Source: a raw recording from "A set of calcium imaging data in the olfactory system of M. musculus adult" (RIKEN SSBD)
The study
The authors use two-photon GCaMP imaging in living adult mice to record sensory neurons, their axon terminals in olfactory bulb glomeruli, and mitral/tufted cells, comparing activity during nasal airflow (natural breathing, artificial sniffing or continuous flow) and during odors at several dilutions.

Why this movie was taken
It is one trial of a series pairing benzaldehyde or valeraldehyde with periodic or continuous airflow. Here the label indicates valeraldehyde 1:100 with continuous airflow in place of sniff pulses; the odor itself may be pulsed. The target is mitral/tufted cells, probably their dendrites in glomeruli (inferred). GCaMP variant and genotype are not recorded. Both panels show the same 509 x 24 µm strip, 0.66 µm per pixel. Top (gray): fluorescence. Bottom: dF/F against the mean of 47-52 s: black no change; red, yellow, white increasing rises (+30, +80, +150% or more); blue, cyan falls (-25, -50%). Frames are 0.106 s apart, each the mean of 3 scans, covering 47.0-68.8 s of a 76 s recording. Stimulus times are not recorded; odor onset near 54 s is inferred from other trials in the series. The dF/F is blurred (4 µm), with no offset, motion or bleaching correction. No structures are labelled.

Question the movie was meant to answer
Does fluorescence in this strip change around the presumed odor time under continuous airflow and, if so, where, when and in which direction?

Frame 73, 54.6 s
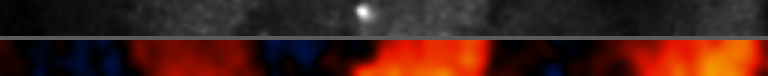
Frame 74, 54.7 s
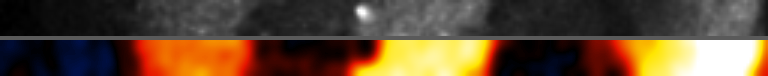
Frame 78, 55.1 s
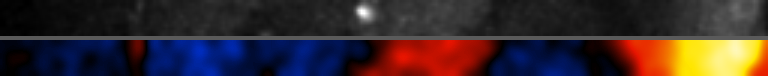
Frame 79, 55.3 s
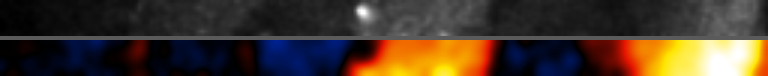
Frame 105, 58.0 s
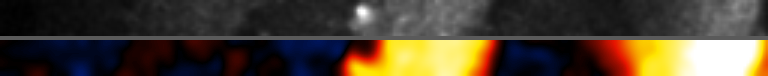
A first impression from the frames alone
The weak glomerulus answers mainly the first beat, then dips, while its neighbours sustain all ten. Frames and notes: it rises to nearly 50% at 54.7 s, falls to about 13% below baseline by 55.1 s, and later reaches only about 15% or less on beats that drive the neighbours to about 150%. A low-affinity input alone predicts small beats throughout, not a large first beat followed by a dip. Inference: fast feedforward or lateral GABA, presynaptic inhibition of its axons, or sensory adaptation makes this an odor-onset channel beside tracking channels.

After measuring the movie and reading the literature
One glomerulus answers mainly the first odor pulse
One unit of the odor map in a mouse's olfactory bulb responds best to the first pulse of a smell and then fades, while two neighbours keep following all ten pulses; it does this in all six trials examined, but how fast it fades varies and other units also fade, more slowly, for the second smell.

What cannot be settled comes first: no sensory-axon, drug, blank-valve or concentration trial was available, so the cause of this finding is untested.

A glomerulus is the bulb's unit for one receptor type. In 6 of 6 trials one glomerulus responds best to the first odor pulse or two and then fades. In valeraldehyde trial 85 its peaks run 0.86, then 0.20 down to about 0.1, while strong glomerulus 1 rises from 2.12 to about 2.75 and stays there. The first/later ratio is 5.7, against 0.8-0.9 in the dim rims of the strong glomeruli. Averaging and black level do not create this: half-rate sampling, whole-beat means and offset-free ratios all keep it. The strip shows only a slice of each glomerulus.

Three results narrow the reader's version. Replicate 84 fades gradually (1.36, 0.56, 0.45, 0.40), and even in 85 a small rhythm remains. The dip at 55.1 s is real but shared by quiet neuropil; it is selective in 0 of 2 valeraldehyde trials. And under benzaldehyde, other regions fade too, more slowly: 'between' and strong glomerulus 2 in 4 of 4 trials, and strong glomerulus 1 in the 2 periodic ones. This is the fastest of a range, not one transient unit beside unvarying trackers.

Simple weak sensitivity is ruled out. With benzaldehyde in continuous air the same glomerulus begins as strongly as its neighbours, about 2.2-2.3, is near zero by the fourth pulse, and stays about half below baseline after odor (2 of 2).

I favour fast adaptation of its excitatory drive, at about 60%. Published glutamate imaging found adapting and biphasic drive that varies by glomerulus and odor and matches mitral/tufted calcium (PMC8059884). Against this, in benzaldehyde small beats persist on a sinking mean, which inhibition could also produce (about 30%); PMC8474650 shows that output can adapt beyond input.

The glomerulus is also the most airflow-driven in the strip. Across quiet and weak columns, airflow drive seemed to predict first-beat size (r 0.87, 0.91), but without this glomerulus r is -0.06 and 0.45. It is a single case; a mechanical contribution needs a blank trial.

The source paper, probably Iwata et al. 2017, could not be opened, so whether it plots this is unknown. What remains new is only an example under apparently pulsed odor in continuous airflow: one glomerulus, one field, two odors.

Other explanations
1. Feedforward or lateral inhibition, including presynaptic GABA-B (about 30%). For: sinking below baseline under benzaldehyde with a preserved small beat swing; long post-odor suppression; field-wide dip after beat 1 in valeraldehyde. Against: that dip is no larger here than in quiet neuropil (0 of 2); PMC8059884 reports little evidence for suppression without reduced glutamate. Presynaptic inhibition would reduce glutamate too and cannot be separated from adaptation here.
2. Mechanical transient at first valve opening as main cause (about 5%). For: this is the most airflow-driven glomerulus (modulation about 0.38), and airflow drive correlates with valeraldehyde first-beat size, r 0.87 and 0.91 over 15 column bins. Against: removing this glomerulus leaves r -0.06 and 0.45 over 9 bins, so the correlation is essentially this one glomerulus; first-beat size depends on odor. A blank trial is missing.
3. Low-affinity input alone (under 3%): predicts a constant first/later ratio; fails in 6 of 6 trials and in the rim comparison.
4. Display, averaging, focus, bleaching or neighbour light (under 2%): see tried_and_rejected.
5. Baseline state: resting level is higher in 85 than 84 (105.5 against 93.2), as in other regions, and may explain part of the trial difference, not the within-trial fall.

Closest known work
NEAREST, opened: PMC8059884. Same: across successive odor inhalations, glutamate drive to individual glomeruli is adapting, facilitating, transient at onset, suppressed or biphasic, varies with odor and concentration, and matches mitral/tufted calcium. Left as new: only the stimulus (apparently odor pulses in continuous airflow) and this one glomerulus's same-field comparison; not a new kind of response.
PMC8474650 (opened): mitral/tufted output adapts more than sensory input; 18/500 output measurements reverse polarity on repeated presentation; diffuse suppressed areas occur. Differs: 3-s pulses 6 s apart, and the reversing type usually starts with a slow rise.
PMC6397952 (opened): some mitral/tufted cells signal concentration change between sniffs; unit recordings.
PMC3610170 (opened): habituating per-sniff glomerular amplitude.
PMC13116878 (opened): glomerulus-specific basal and airflow activity; cites Iwata 2017.
PMC8127944 (opened): glomeruli follow plume fluctuations; first and last seconds omitted from dynamics analysis.
PMC4585128 (not opened; abstract seen): habituation and peripheral input.

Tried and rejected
Could processing have made it? Averaging 3 scans to 0.106 s gives about 5.6 frames per beat, so peaks may be clipped: using every second frame changes the ratio to 4.1 or 6.2 (85) and 4.5 or 3.3 (84), never near 1, and whole-beat means agree. Black level: the offset-free absolute first/later ratio is 5.67 (85) and 4.13 (84). Gamma: undone. Saturation: about 0.03% of pixels. The 24 um strip is an excerpt: the rest of the glomerulus and its neighbours are unseen. Focus or bleaching: sustained neighbours in the same frames. Neighbour light: the quiet region between does not show the beats.
Rejected: selective dip; low affinity alone; complete silence after beat 1; airflow correlation as general.
Not usable: bright-spot centroid as a motion gauge during odor, because adjacent neuropil brightens; dark-strip offset check, clipped near black. Trials 80-83 are shifted about 4-7 px; regions were shifted to match. In periodic air the baseline includes sniff-driven peaks, so 'below baseline' there partly means lost sniff responses.

